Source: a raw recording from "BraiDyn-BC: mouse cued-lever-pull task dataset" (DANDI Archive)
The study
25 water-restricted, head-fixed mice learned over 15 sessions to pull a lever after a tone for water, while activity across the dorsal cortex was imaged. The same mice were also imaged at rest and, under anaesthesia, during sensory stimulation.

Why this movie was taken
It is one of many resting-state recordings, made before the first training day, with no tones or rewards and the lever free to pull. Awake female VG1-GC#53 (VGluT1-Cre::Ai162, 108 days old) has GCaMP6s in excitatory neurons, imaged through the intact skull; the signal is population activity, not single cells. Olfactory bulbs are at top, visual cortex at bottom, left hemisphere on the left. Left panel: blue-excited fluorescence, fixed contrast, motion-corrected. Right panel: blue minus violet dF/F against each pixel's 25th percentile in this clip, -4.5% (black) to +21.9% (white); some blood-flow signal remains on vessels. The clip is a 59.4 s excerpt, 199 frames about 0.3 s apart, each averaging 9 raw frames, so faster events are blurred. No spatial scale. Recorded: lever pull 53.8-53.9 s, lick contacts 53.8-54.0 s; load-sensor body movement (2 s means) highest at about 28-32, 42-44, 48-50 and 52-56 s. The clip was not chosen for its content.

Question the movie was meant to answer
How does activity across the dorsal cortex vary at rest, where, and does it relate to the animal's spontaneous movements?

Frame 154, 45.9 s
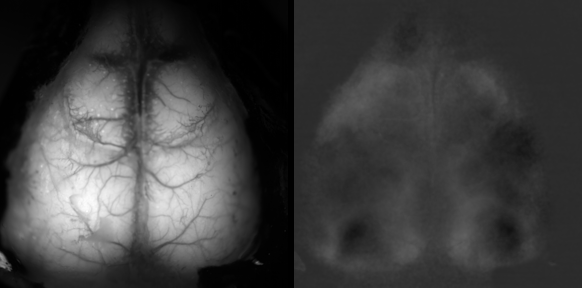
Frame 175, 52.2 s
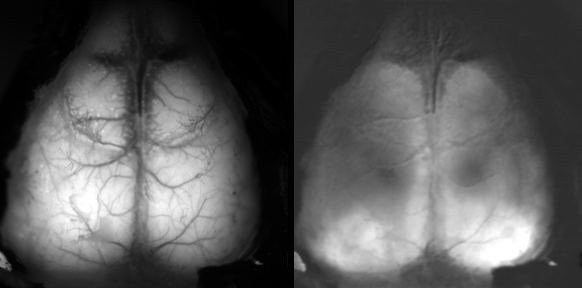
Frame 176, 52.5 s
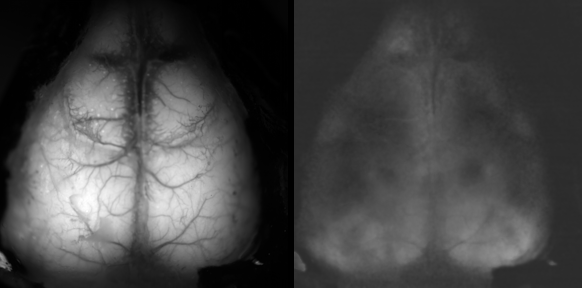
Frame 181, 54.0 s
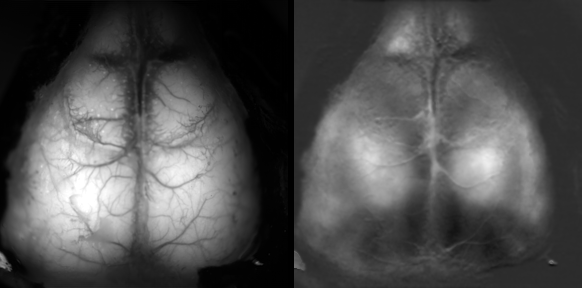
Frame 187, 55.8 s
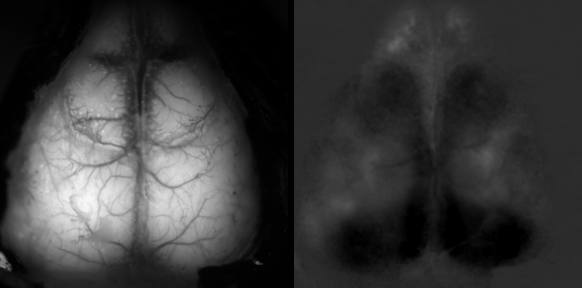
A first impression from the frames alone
The left visual patch that makes focal highs is the patch that goes deeply low beforehand. Seen: the left patch that is selectively low at 45.9 s is, within contact-sheet accuracy, the site of the strong focus at 47.4 s. The same place lies within the deep low at 57.6 s and becomes the focus at 59.4 s. Both delays are about 1.5–1.8 s. Other lows are also followed by activity on the same side: right visual low at 13.5 s then a right-stronger response at 15.0 s, and left-deepest low at 33.9 s then a left-stronger burst at 35.4 s. Counterexamples: the left-deepest low at 25.2 s is followed by a right focus at 27.0 s, the left low at 37.2 s has no clear left burst, and the 44.4 s focus lies slightly more lateral. The notes treated the foci and the lows as separate phenomena. Inference: local rebound after inhibition or thalamic withdrawal, or visual input turned off and on by eye movement or eyelid closure.

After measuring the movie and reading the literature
Visual-cortex dips do not predict later bright spots
In a resting mouse the signal in visual cortex sometimes dips before a bright spot appears at the same place, but across this one-minute clip the depth, side and place of a dip did not tell where or how strongly the next brightening came (same site unusually low beforehand in 16 of 32 bright spots).

Tests that could not be run come first: eye video, darkness and 30 Hz data were not available, so the mechanism is untested. The tests that could be run mostly went against the claim.

The first reader proposed that the patch of visual cortex which goes deeply quiet is the patch that lights up 1.5-1.8 s later. The pictures are real. The left focus at 47.4 s lies 8 px from the centre of the 45.9 s low, and the focus falls to -2.9% before reaching 10.8%. The left-deeper low at 34.2 s precedes a left-stronger burst. But the 45.9 s low is bilateral, is the fading centre of a burst 0.6 s earlier, and already contains a small bright spot at 46.2 s. The 57.9 s low is bilateral and clipped; the first rise afterwards is stronger on the right. The 36.6 s left low is followed by right-stronger activity.

Across the clip, the focus site was lower in the preceding low than in unrelated lows for 16 of 32 foci. Trough and next peak took opposite sides in 8 of 19. Rises after lows matched phase-randomised surrogates (0.71 vs 0.72 SD) and did not grow with depth, while an injected rebound was found at z=5. No other movie of five shows the full claim; one shows an excess rise without depth or site dependence, and one shows a deficit.

One measurement points the other way. In 3 of 3 movies of this mouse, and 0 of 3 other mice, the pattern at a low resembles the next peak less than surrogates predict. After removing each pixel's gain the correlation stays positive, so it is not low-becomes-high; the previous peak is often poorly matched too. I read this as fast pattern turnover, which is inference.

In this clip lows relate better to what came before: highs before lows are unusually large (z=3.9) and trough side is opposite to the previous peak (r=-0.46). The first asymmetry exceeds z=3 in only 2 of 6 movies and disappears here if the violet weight is doubled, so blood volume may contribute. The lows are nevertheless in blue fluorescence, without measurable image shift.

The percentile baseline guarantees dark values, and clipping and 0.3 s averaging blur depth and delay, but they do not create the 47.4 s focus. The source passages read do not analyse this. The nearest opened paper, PMC6510533, reports fast, mostly bilateral ongoing activity that is less bilateral in monocular V1. Nothing new is established; I judge the predictive link a selection effect.

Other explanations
1) Local rebound after inhibition or thalamic withdrawal (about 6%). Needs: excess later rise, depth and site dependence (run; all at chance in main), and cell or thalamic recordings (cannot be run). For: 45.9 to 47.4 s, 34.2 to 35.4 s; pattern turnover in this mouse. Against: checks.
2) Eye movement or eyelid closure (about 10% for single events). Needs right-eye video, which the paper says was recorded but was not in the tools, and darkness. Untested. For: compact spots inside broad lows.
3) Residual blood-volume dips after bursts (likely contributor, not sole cause). For: checks. Against: at 46.2 s corrected signal is -2.9 while implied violet is -1.4.
4) Display and processing: 25th-percentile baseline guarantees negative values; clipping flattens the 57.6-57.9 s low; 9-frame averaging blurs delays to 0.3 s; the excerpt ends on the 59.4 s focus. These could make lows look special but do not create the 47.4 s focus.
5) Motion: rejected for left-panel shifts (≤0.05 px).

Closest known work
PMC6510533 (opened, passages), nearest: widefield voltage and calcium in mice; ongoing fluctuations mostly bilateral, less so in monocular V1; left-right cross-correlation falls to 0 in about 100 ms and in some mice turns negative. Same: fast, mostly bilateral fluctuation with side differences in V1. Differs: the passages read have no low-triggered focal test.
PMC12369306 (opened, passages): post-inhibitory rebound in V1 after optogenetic interneuron activation, isoflurane, 0.5 s post-light window. Same: proposed mechanism. Differs: imposed inhibition, single units, shorter times.
PMC9534749 (not opened, abstract): saccades evoke distinct V1 patterns via visual and pulvinar input; bears on the eye rival.
PMC5604087 (not opened, opening only): aberrant large events in some GCaMP6 lines; not tested here.
Left as new: nothing established.

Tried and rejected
- Fixed-window ranking of foci gave 0.37 (11/24 below 0.25), apparently for the claim. Comparison with unrelated lows removes it: raw 0.33 vs 0.34, z-scored 0.55 vs 0.52.
- Pattern-only low-triggered rise: main p=0.69; rec_16131032 p=0.016 but tiny (0.07 vs -0.01 SD). That movie also has 19/31 and 21/32 foci lower than in other lows, yet fewer rises than surrogates.
- Side of trough vs next peak in main: r=0.04 is below the surrogate 0.28 (p=0.05-0.07); not inverted.
- rec_16130949 side r=-0.45 vs surrogate 0.56 (p<0.01), but -0.10 with 15 troughs: unstable, and a task session.
- Depth of the visual-mean trough vs next peak in main: r=+0.57, meaning deeper lows precede SMALLER peaks.
- Post-burst dip as a finding in itself: above z=3 in 2 of 6, sensitive to violet weight.
- Sites rank high in the low after a focus (0.77): persistence.
Limits: no correction for multiple tests; blue reconstruction from an 8-bit gamma-coded panel is approximate; surrogates assume linear, stationary signals.

